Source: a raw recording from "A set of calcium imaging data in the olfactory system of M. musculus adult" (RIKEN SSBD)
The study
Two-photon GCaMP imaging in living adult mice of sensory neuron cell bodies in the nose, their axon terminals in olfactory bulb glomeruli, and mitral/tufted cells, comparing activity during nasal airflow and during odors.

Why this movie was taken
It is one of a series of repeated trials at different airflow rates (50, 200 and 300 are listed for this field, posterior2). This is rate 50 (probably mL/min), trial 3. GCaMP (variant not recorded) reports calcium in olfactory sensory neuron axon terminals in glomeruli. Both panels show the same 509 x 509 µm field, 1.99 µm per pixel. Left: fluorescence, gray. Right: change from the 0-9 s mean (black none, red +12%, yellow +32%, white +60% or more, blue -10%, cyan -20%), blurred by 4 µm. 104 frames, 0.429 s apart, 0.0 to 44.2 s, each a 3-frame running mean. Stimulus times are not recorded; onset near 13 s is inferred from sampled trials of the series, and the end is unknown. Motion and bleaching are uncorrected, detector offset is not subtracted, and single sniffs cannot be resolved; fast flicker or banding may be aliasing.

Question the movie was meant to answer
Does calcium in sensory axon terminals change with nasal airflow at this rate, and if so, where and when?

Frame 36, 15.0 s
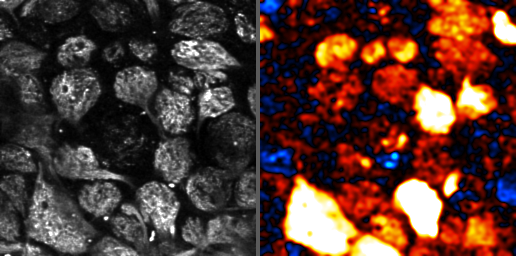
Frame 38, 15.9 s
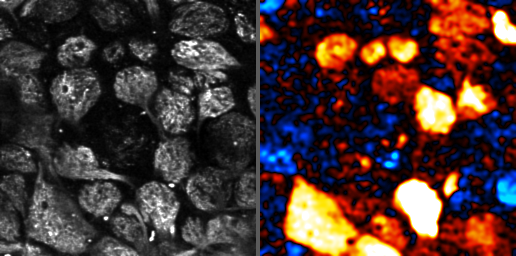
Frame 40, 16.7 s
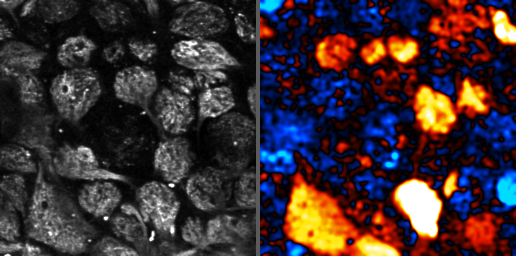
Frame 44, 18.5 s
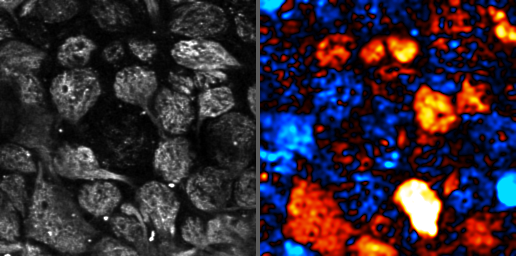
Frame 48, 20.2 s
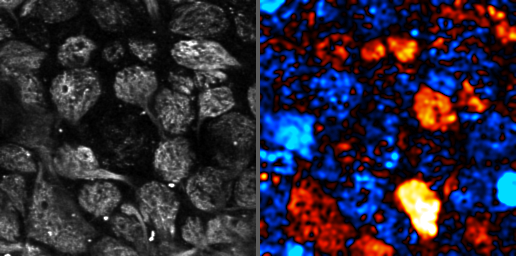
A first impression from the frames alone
Rebound does not scale with suppression: a shallow dip precedes the largest late rise, while the deepest falls have none. The frames show the left-margin glomerulus dipping only to about -7 to -16%, among the first falls at 15.0 s, then overshooting to +40%. The right-margin glomerulus reaches the -20% floor and only creeps back to about -5%, while the hazy tissue and lower-left patch return to baseline without a clear overshoot. If the late rise were a generic release from inhibition, deeper suppression would be expected to give larger rebounds. Inference: the late rise may be a receptor-specific drive, such as a different stimulus reaching the nose when flow stops, with the earlier dip a separate event.

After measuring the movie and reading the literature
Airflow-off rise unrelated to how deep calcium fell
In a mouse's smell centre, one cluster of nose-nerve endings dims modestly during airflow and then brightens strongly about when flow seems to stop (five of six recordings), while neighbours that dim more only recover; in the sixth recording, the only strongest-airflow one opened, the large rise was missing.

What cannot be settled comes first: there are no stimulus, breathing, clean-air or drug data, and one field. The cause of the late rise is untested.

Sensory neurons of one receptor type converge on a glomerulus, so each patch reports one kind of input (established knowledge). The first reader saw that the patch with the largest late rise had a modest dip, while the patches that fell most had none.

That pattern is real. In the main movie the left-margin glomerulus falls 20% and then rises 59% above baseline; the right-margin glomerulus falls 45% and never regains baseline; haze and upper-left corner fall 36-38% without a clear overshoot. Of 13 suppressed units, only the left one exceeds +15% late, in five of six movies. It fails at rate 300, where its dip is deepest. Dip depth does not predict a larger late rise in any of six movies; correlations are negative, partly because deep dips recover slowly. A few other units overshoot weakly, about as much as the whole field drifts.

Could the processing have made it? The colour panel clips at -20% and keeps the detector offset, which hid the true dips but not the ranking: an offset sweep and surround subtraction keep the contrast. The running mean only blurs timing by about 0.4 s. Bleaching is uncorrected but could not lift one glomerulus by 59%. In-plane drift is at most 0.25 px within trials. This is a single optical plane, and texture changes by the last two movies suggest focus drift between trials.

An activated glomerulus drops sharply from 23.2-23.6 s, probably flow end, and the left one rises fastest at 24.9-26.2 s. A large excited glomerulus also shows a small second rise, 4-14 points in six of six movies after surround correction. A uniform release from inhibition is therefore unlikely. A glomerulus-specific off-response is my best account (about 70%), but rebound with glomerulus-specific gain remains possible, because dip depth is bounded by resting calcium.

The first reader's view that dip and rise are separate events is not shown: a resting drive withdrawn by flow and then returning fits both. The left glomerulus's rest climbs 2.5-fold across movies while overshoot shrinks. This is only a lead: the ratio has rest in its denominator, rate and order are confounded, and the absolute rise does not fall over the four rate-50 trials.

The nearest opened paper, PMC3578271, reports 2% OFF and 11% inhibited glomerular regions to odour. What is left as new is one airflow case in sensory axons where off-response size is not predicted by dip depth. The probable source paper was unavailable.

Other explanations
1. Rebound (intrinsic or presynaptic) with glomerulus-specific gain, about 25%. For: dip then overshoot in one glomerulus. Against: deeper dips give none; smaller late rise in an excited glomerulus. Lack of scaling weakens only the uniform version.
2. Subtype of the best explanation, about 45%: a stimulus or drive removed by flow returns when flow stops (stagnant or endogenous odour, breathing, flow-suppressed drive). For: dip and rise bracket the probable flow period. Against: no stimulus trace.
3. Subtype, about 25%: separate excitatory stimulus at flow end, unrelated dip (first reader). For: peak 51-67% above baseline at rate 50. Against: nothing shows independence.
4. Tissue or focus movement, about 5% for the within-trial rise. For: left texture correlation with the main movie falls to 0.68 (200_1) and 0.57 (300_2), the lowest of ten regions. Against: sharp single-glomerulus change, constant geometry, repeats. Serious for the between-trial baseline climb and for the loss at 300.
5. Clipping, offset or display processing, below 5% for the contrast. The colour clip did hide the true depth; offset sweep keeps the contrast.
6. Indicator ceiling hiding the rise at 300, about 25% for that trial. Not display saturation; ceiling untested.

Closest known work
NEAREST, PMC3578271 (passages opened): of 91 responding glomerular regions in mouse, 87% ON, 11% inhibited, 2% OFF; OFF latency followed odour duration. Same: inhibited and OFF classes exist and OFF is rare. Differs: juxtaglomerular cells and bulk dye, odour not airflow. Left as new: in sensory axons under airflow, one unit shows both inhibited and OFF phases, and its OFF size is not predicted by dip depth across neighbours.
PMC13116878 (passages opened): basal glomerular activity driven partly by endogenous OSN spiking and airflow; about half of glomeruli respond to airflow in earlier work. No rebound in passages read.
PMC7335155 (passages opened): OSN axon imaging, inhibitory responses seen more easily in glomeruli; GABAb/D2 named as possible terminal suppression. Odour mixtures, not airflow.
PMC8059884 (passages opened): suppressive glutamate signals in glomeruli; different signal.
PMC9352350, PMC3027679 (passages opened): nothing relevant to rebound found.
PMC5676773 (abstract only): odour inhibition of tonic activity in fly OSNs.

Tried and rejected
First segmentation failed on a library argument, redone, then repeated with one box per glomerulus because segments were not independent. A timing script stopped after most output, completed in a check. Clipping or offset as the cause: rejected. Spill-over from surround into the left glomerulus: rejected, surround late change -10 to +1%. Spill-over as the cause of the lower-left second rise: not sufficient, it survives 0.7 x surround subtraction in 6 of 6. 'Left falls first': rejected. 'Deeper dip causes smaller rebound': not claimed, since incomplete recovery contributes, although 12 units without the left one stay negative at 33-39 s (rho -0.61, p=0.036). Left dip depth vs overshoot across movies: rho -0.6, p=0.21, n=6, inconclusive.

